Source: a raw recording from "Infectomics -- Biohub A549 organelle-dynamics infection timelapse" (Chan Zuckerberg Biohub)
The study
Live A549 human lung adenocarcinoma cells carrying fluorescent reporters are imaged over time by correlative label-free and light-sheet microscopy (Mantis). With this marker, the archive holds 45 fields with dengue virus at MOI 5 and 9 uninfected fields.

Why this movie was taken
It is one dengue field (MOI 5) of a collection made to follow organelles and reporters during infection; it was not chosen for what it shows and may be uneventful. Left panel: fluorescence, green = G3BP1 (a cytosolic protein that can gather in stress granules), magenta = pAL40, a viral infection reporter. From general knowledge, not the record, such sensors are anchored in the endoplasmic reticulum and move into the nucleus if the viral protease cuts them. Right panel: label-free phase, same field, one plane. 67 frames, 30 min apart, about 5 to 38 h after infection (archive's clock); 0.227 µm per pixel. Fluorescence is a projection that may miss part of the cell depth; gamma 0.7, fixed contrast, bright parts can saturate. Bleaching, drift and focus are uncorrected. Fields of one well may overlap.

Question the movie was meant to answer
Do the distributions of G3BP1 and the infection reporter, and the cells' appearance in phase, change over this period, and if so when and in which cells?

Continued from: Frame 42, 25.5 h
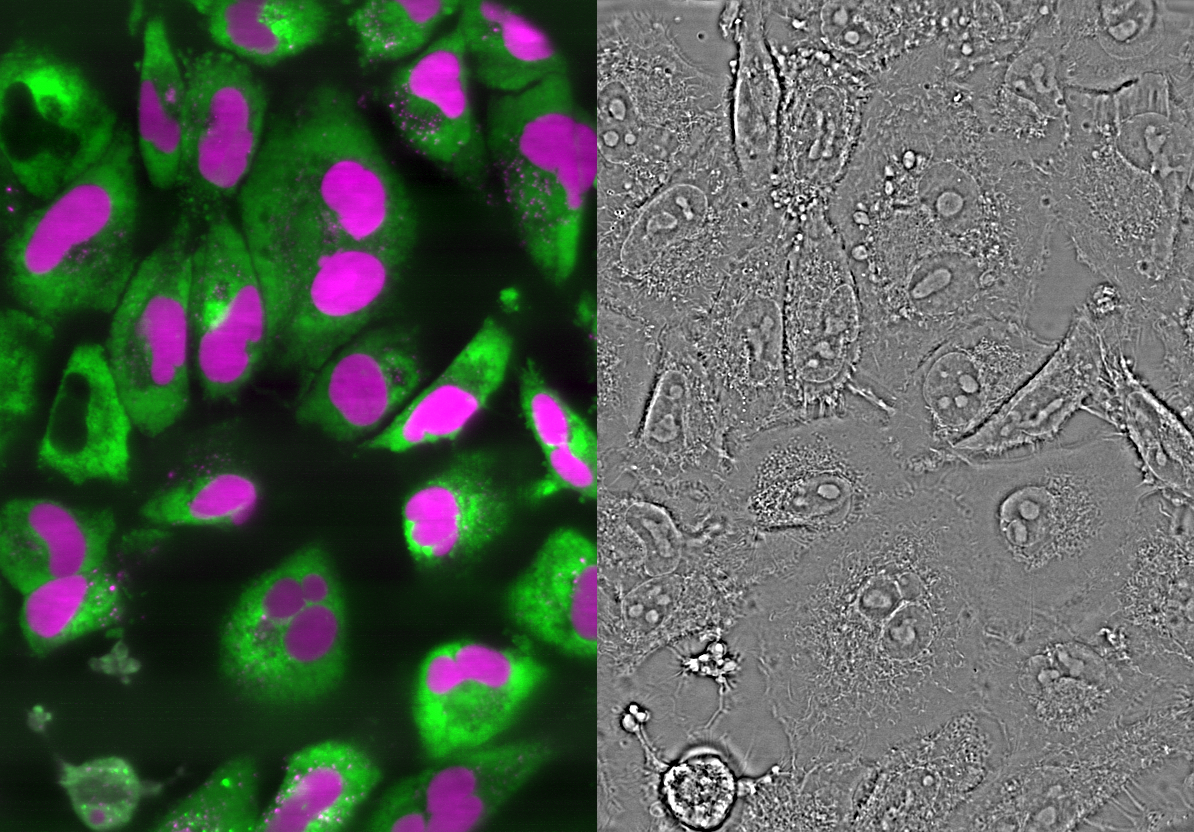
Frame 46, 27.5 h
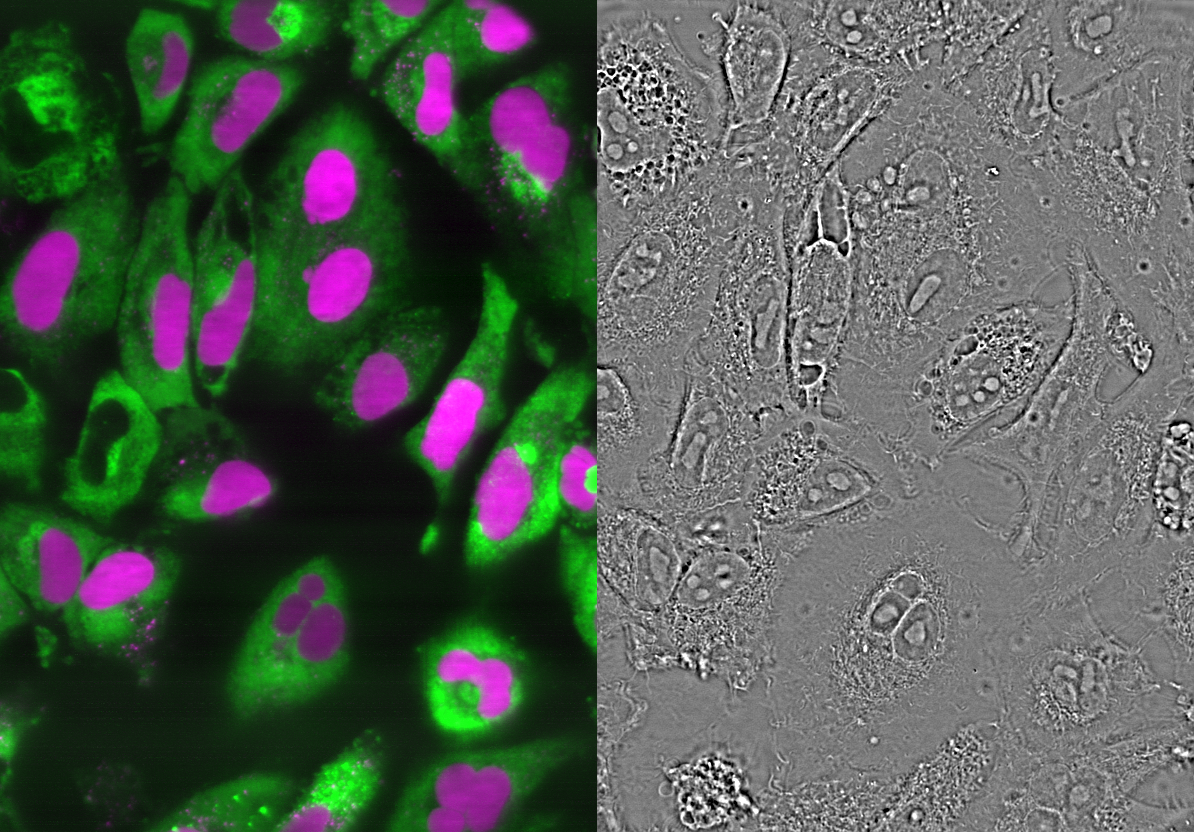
The doubtful lower cell now dies outright, while several others become vacuolated. Between 26 and 26.5 h its body collapses into a granular mass and loses nearly all G3BP1 and reporter. This fits membrane rupture after slow death and settles the earlier uncertainty.

A left-centre cell is already packed with small vacuoles at 26 h and partly clears them by 27.5 h. Larger clear vacuoles open at both ends of one upper spindle-shaped cell from 26.5 h and enlarge, displacing G3BP1. Phase shows many smaller ones in the cell beside the bright spindle and in the reporter-dark upper-left cell, whose G3BP1 turns patchy. Swollen endosomes, macropinosomes or ER could explain them. The upper-left cell carries almost no reporter, so its infection is unknown, and the link between vacuoles and infection stays open.

In the lower bright-nucleus cell, the scattered G3BP1 granules give way to a few large bodies by 26–26.5 h and then mainly one beside the nucleus, as expected if granules fuse. Its narrow neighbour rounds and blebs but retains nuclear reporter.

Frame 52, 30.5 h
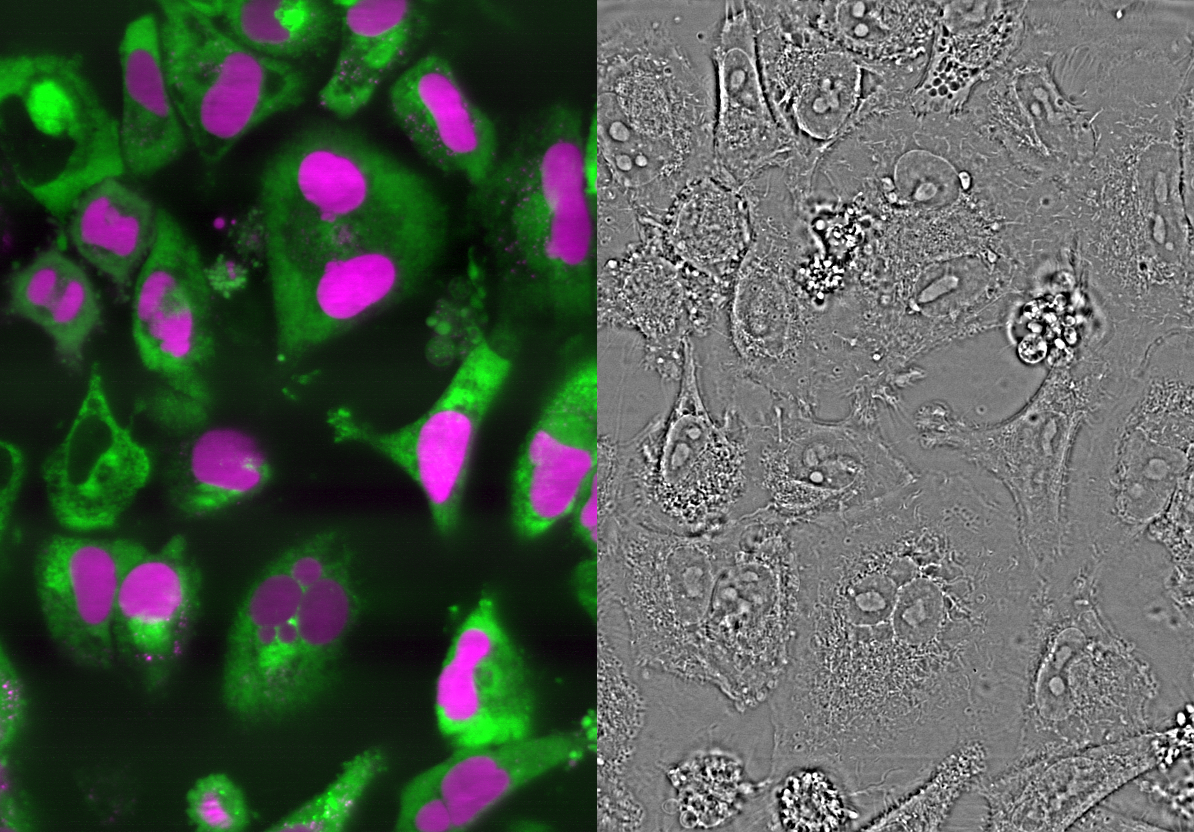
Vacuolation now takes two courses, and three reporter-positive cells die, two of them after it. In the upper spindle-shaped cell the vacuoles shrink by 28.5 h, yet by 29 h it has collapsed into blebs that later disperse. The cell beside the bright spindle forms G3BP1 foci around 28 h, vacuolates further by 30 h, then collapses by 30.5 h as its nuclear reporter breaks up. The reporter-positive cell at the lower margin, which carries G3BP1 foci at 28.5–29 h, collapses into a blebbed remnant by 30.5 h. Blebbing suggests apoptosis, but secondary lysis or another death pathway is possible. The reporter-dark upper-left cell instead clears its vacuoles and regains smoother G3BP1, so vacuolation alone does not commit a cell to death.

The upper binucleate cell mounts a brief G3BP1 response: foci emerge at 28.5 h, peak at 29 h and vanish by 30 h, with diffuse G3BP1 restored. This fits reversible stress granules despite strong nuclear reporter.

A fifth reporter-positive cell, at the left, divides: reporter spreads through its cytoplasm at 28.5 h, it rounds by 29 h, still shows a plate at 29.5 h, and two daughters have reimported reporter by 30.5 h. It takes longer than the earlier divisions, which were over within about an hour.

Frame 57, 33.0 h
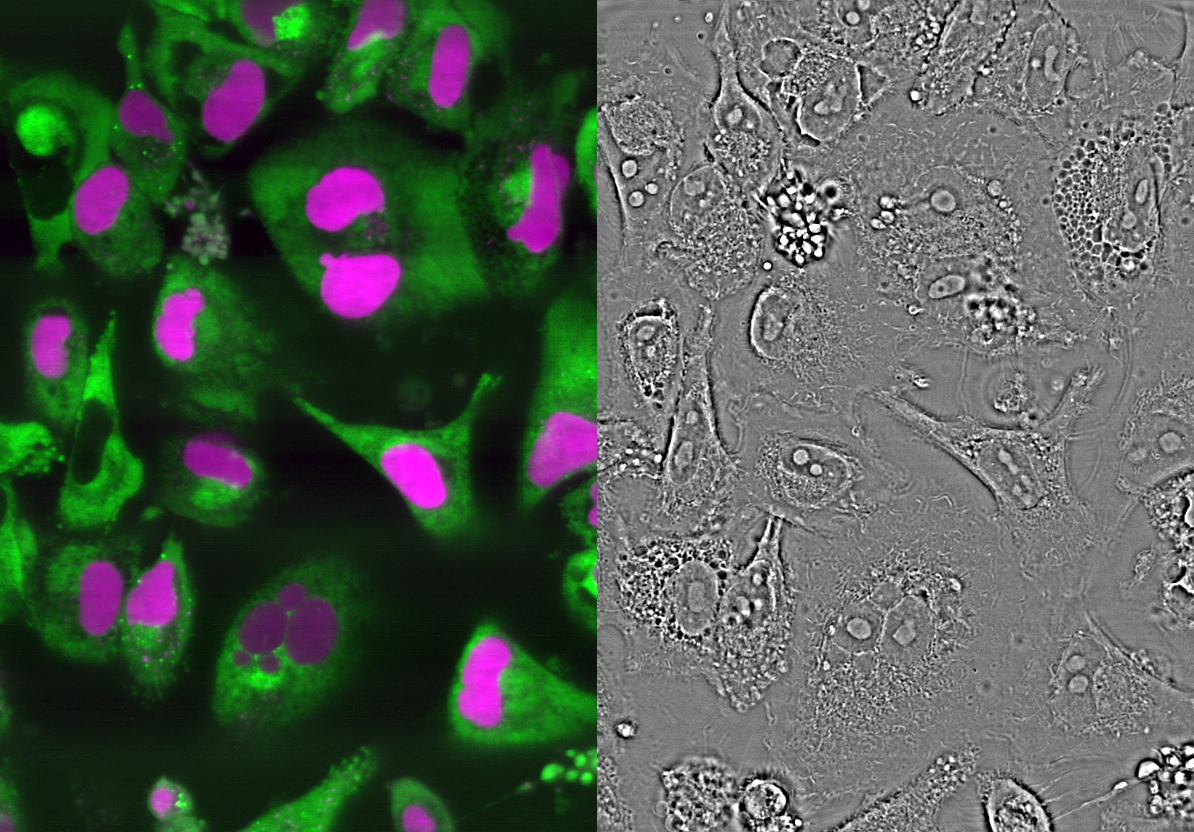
Vacuoles continue to fill and empty, with different cells in different phases. In the reporter-dark cell at the left, the large vacuoles near its tip clear by 32.5 h, and G3BP1 becomes smooth again; the cell at the top margin loses its honeycomb too. In contrast, the bright-nucleus cell at the right packs with vacuoles from 32 h, as does the left member of the lower-left pair. This supports a reversible swelling of membrane compartments, but not a specific cause or link to infection.

A sixth reporter-positive cell, at the bottom, probably divides: reporter floods its smoothing cytoplasm at 31.5 h, it rounds by 32 h, and by 33 h at least one respread cell with nuclear reporter lies there.

The cell that collapsed beside the bright spindle shows faint reporter-filled bodies at 31 h, probably nuclear remnants; its remains then scatter and fade, fitting secondary lysis. Small G3BP1 foci appear in one upper-left cell at 31.5 h and become more numerous by 33 h. The large binucleate cell's nuclei become more lobed, probably through cytoskeletal or perinuclear membrane forces.

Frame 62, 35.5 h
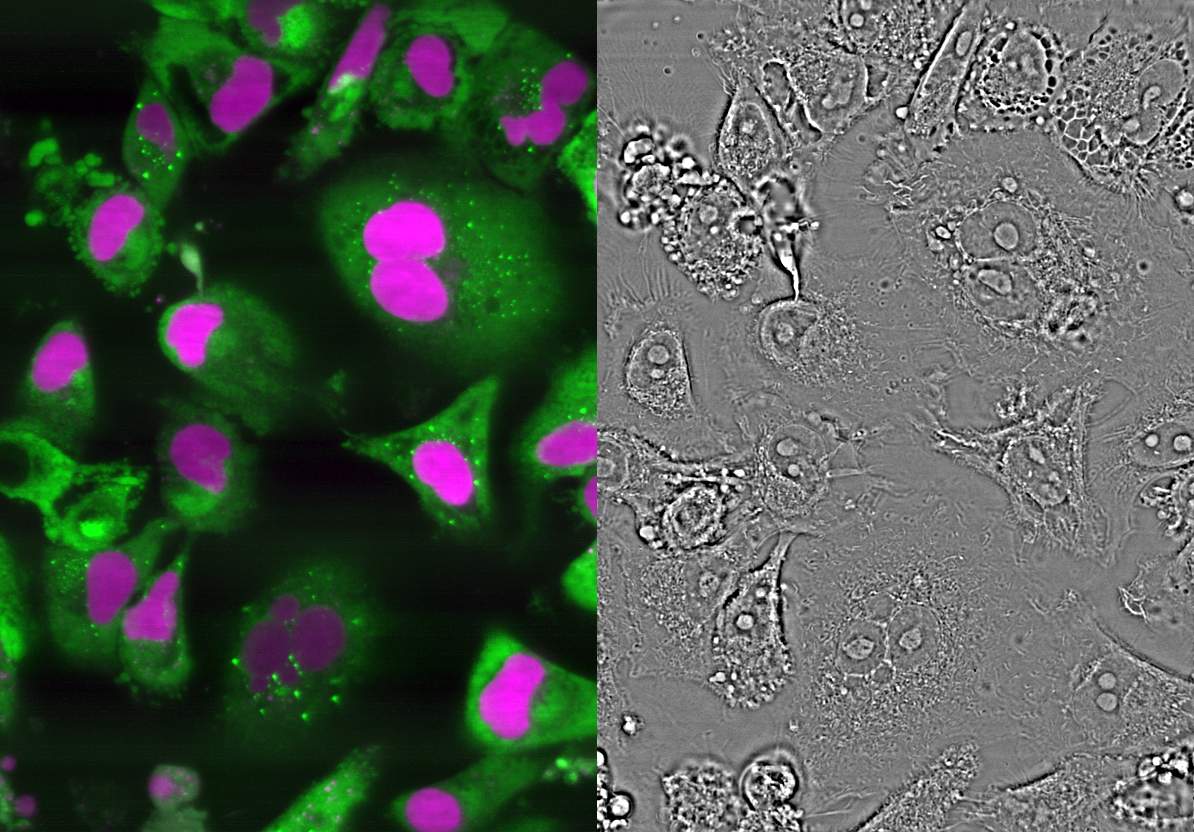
G3BP1 granule assembly now spreads through much of the field, the most widespread such response so far. Foci build in the multilobed-nucleus cell from 33.5 h, in the spindle cell and the vacuolated cell at the upper right by 34–34.5 h, and in the large binucleate cell at 35 h, becoming numerous by 35.5 h. The last is its second episode, so the pathway can be re-engaged after dissolution. Strong nuclear reporter in most of these cells argues against complete viral suppression. The onsets spread over two hours and uninfected fields show no such rise, which points to stress inside the cells or this well rather than a disturbance of the whole plate. Whether these are stress granules or RNase L bodies cannot be told from G3BP1.

The reporter-dark upper-left cell, which had cleared its vacuoles by 30.5 h, collapses into G3BP1-containing blebs between 35 and 35.5 h, so that recovery did not last. The other dark-nucleus cell shortens and rounds around 35 h.

Vacuoles clear from the spindle cell and the lower-left cell, but coarsen in the upper-right cell as its nucleus becomes lobed. The binucleate cell's nuclei draw together, probably through cytoskeletal forces.

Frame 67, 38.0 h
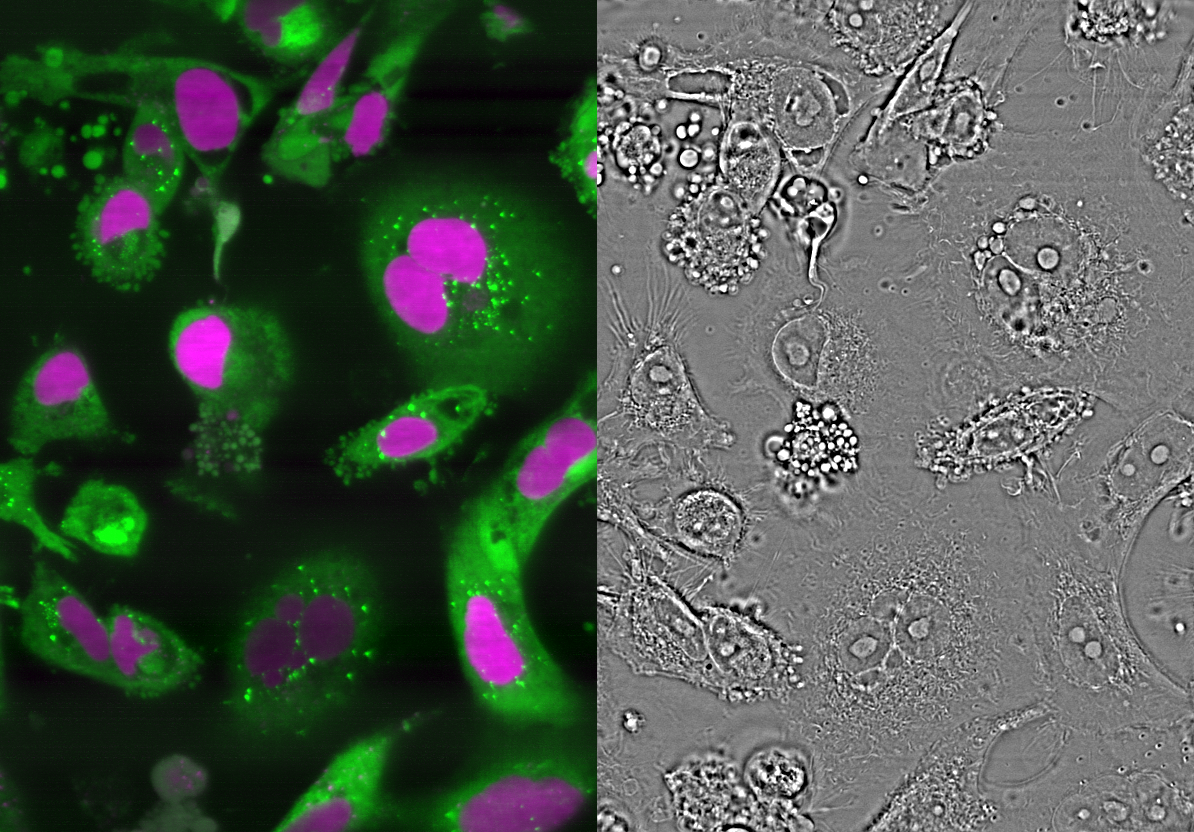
Death now overtakes more reporter-positive cells, while G3BP1 granule assembly continues in survivors. The left-centre cell is flat with an intact nucleus at 35.5 h, blebbed around a folded nucleus by 36 h, and fragmented by 37 h. Its reporter ends up in small round bodies and its G3BP1 in separate blebs, strongly suggesting apoptosis. It shows only a soft G3BP1 patch beside the nucleus beforehand, with no clear foci, so visible stress granules are not a required prelude to death. The vacuole-packed upper-right cell holds foci until 37.5 h, then collapses by 38 h.

In the large binucleate cell, foci grow and gather beside the nuclei, outlasting its earlier brief episode; fusion or continued recruitment could explain this. The spindle cell's foci also enlarge before it contracts and blebs at 38 h, but its retained nuclear reporter leaves its fate open.

The reporter-dark lower-left cell rounds, still holding G3BP1, while the dead upper-left cell's blebs swell and scatter. Both carry almost no reporter even in the cytoplasm, so they may be infected without showing it, and their fate does not separate infection from other causes of death.

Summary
In A549 cells, dengue polyprotein processing requires NS2B-NS3, and pAL40 probably reports that protease by releasing a soluble fragment into nuclei. At 5 h the reporter was mainly perinuclear puncta and G3BP1 was diffuse. Nuclear reporter then rose cell by cell, faintly from about 6.5–7 h and clearly by 9 h, and about three quarters of scored nuclei exceeded their cytoplasm by half or more at 14 h. A few cells never lit up, but they carried almost no reporter at all and cannot be scored. Reporter-rich cells still divided (five clear cases between 11.5 and 30.5 h, another probable near 32 h). Mixing of reporter into the mitotic cytoplasm and its quick reimport fit a soluble nuclear fragment.

G3BP1 condensed into foci from 11 h. Foci dissolved or coarsened and sometimes returned, with the broadest response at 33.5–38 h. They may be stress granules or RNase L bodies, which A549 cells form when RNase L is activated (PMC10830107). Vacuoles were common from 26 h and sometimes reversed. Blebbing deaths began by 17 h and became frequent after 29 h, mostly in reporter-positive cells.

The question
Largely answered. Both distributions and the phase appearance change, asynchronously. The reporter moves from puncta to mostly nuclear signal: compare 5.0 h with 14.0 and 19.5 h. In two uninfected fields nearly all nuclei stayed dark to 38 h (at most 15% passed the same threshold), while a second infected well changed like this one, so nuclear entry depends on infection. G3BP1 foci appear in single cells (11–14 h, lower cell at 14.0 h), recur, and are clearest in several cells at 38.0 h; uninfected fields show no such rise, but the other infected well lacks this late wave. Phase shows mitotic rounding (11.5, 17.5, 19.0 h), vacuoles (26–33 h), and collapse (16.5, 30.5, 35.5–38 h). Refractile, collapsed area reaches about 10% here and 5% in the other infected well, against 1–2% in uninfected fields, where a cell occasionally dies too. Infection therefore probably drives most deaths, but no single death can be assigned: there is no viral antigen, direct cleavage readout, or granule marker besides G3BP1. Cells also move in and out of view, and the field shifts by about 7 µm at 25.0 and again at 25.5 h.

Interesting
1. Reporter puncta thin out from 5.0 to 38.0 h, but this is not purely viral: they fall by about 70% here and by 55–60% in uninfected fields. They persisted through nuclear envelope breakdown at 19.0 h, so they are probably a poorly soluble pool lost by bleaching, dilution or turnover, with some extra loss after infection. Loss: sure; viral share: unsure. Test with LAMP1 and ER markers, a protease inhibitor, and a cleavage-resistant reporter.

2. Many nuclei have several irregular nucleoli early, but one or two compact, round ones at 25.5 and 38.0 h. Uninfected nuclei at 38 h still show several irregular nucleoli, and the second infected well has compact ones. This could mean reduced rRNA synthesis or RNA decay by RNase L, which alters nucleoli in other work (PMC9058542). Moderately sure, as one phase plane may miss nucleoli. Test with fibrillarin or NPM1 imaging, 5-ethynyluridine labelling, and RNase L-null cells.

3. The large binucleate cell, rich in nuclear reporter, forms G3BP1 foci at 28.5–29.5 h, clears them by 30 h, and rebuilds them from 35 h. Repeated translational stress is possible despite probable protease activity. The pattern is clear; the granule type is not. Test with TIA-1, phospho-eIF2α and puromycin labelling, in PKR-null and RNase L-null cells.

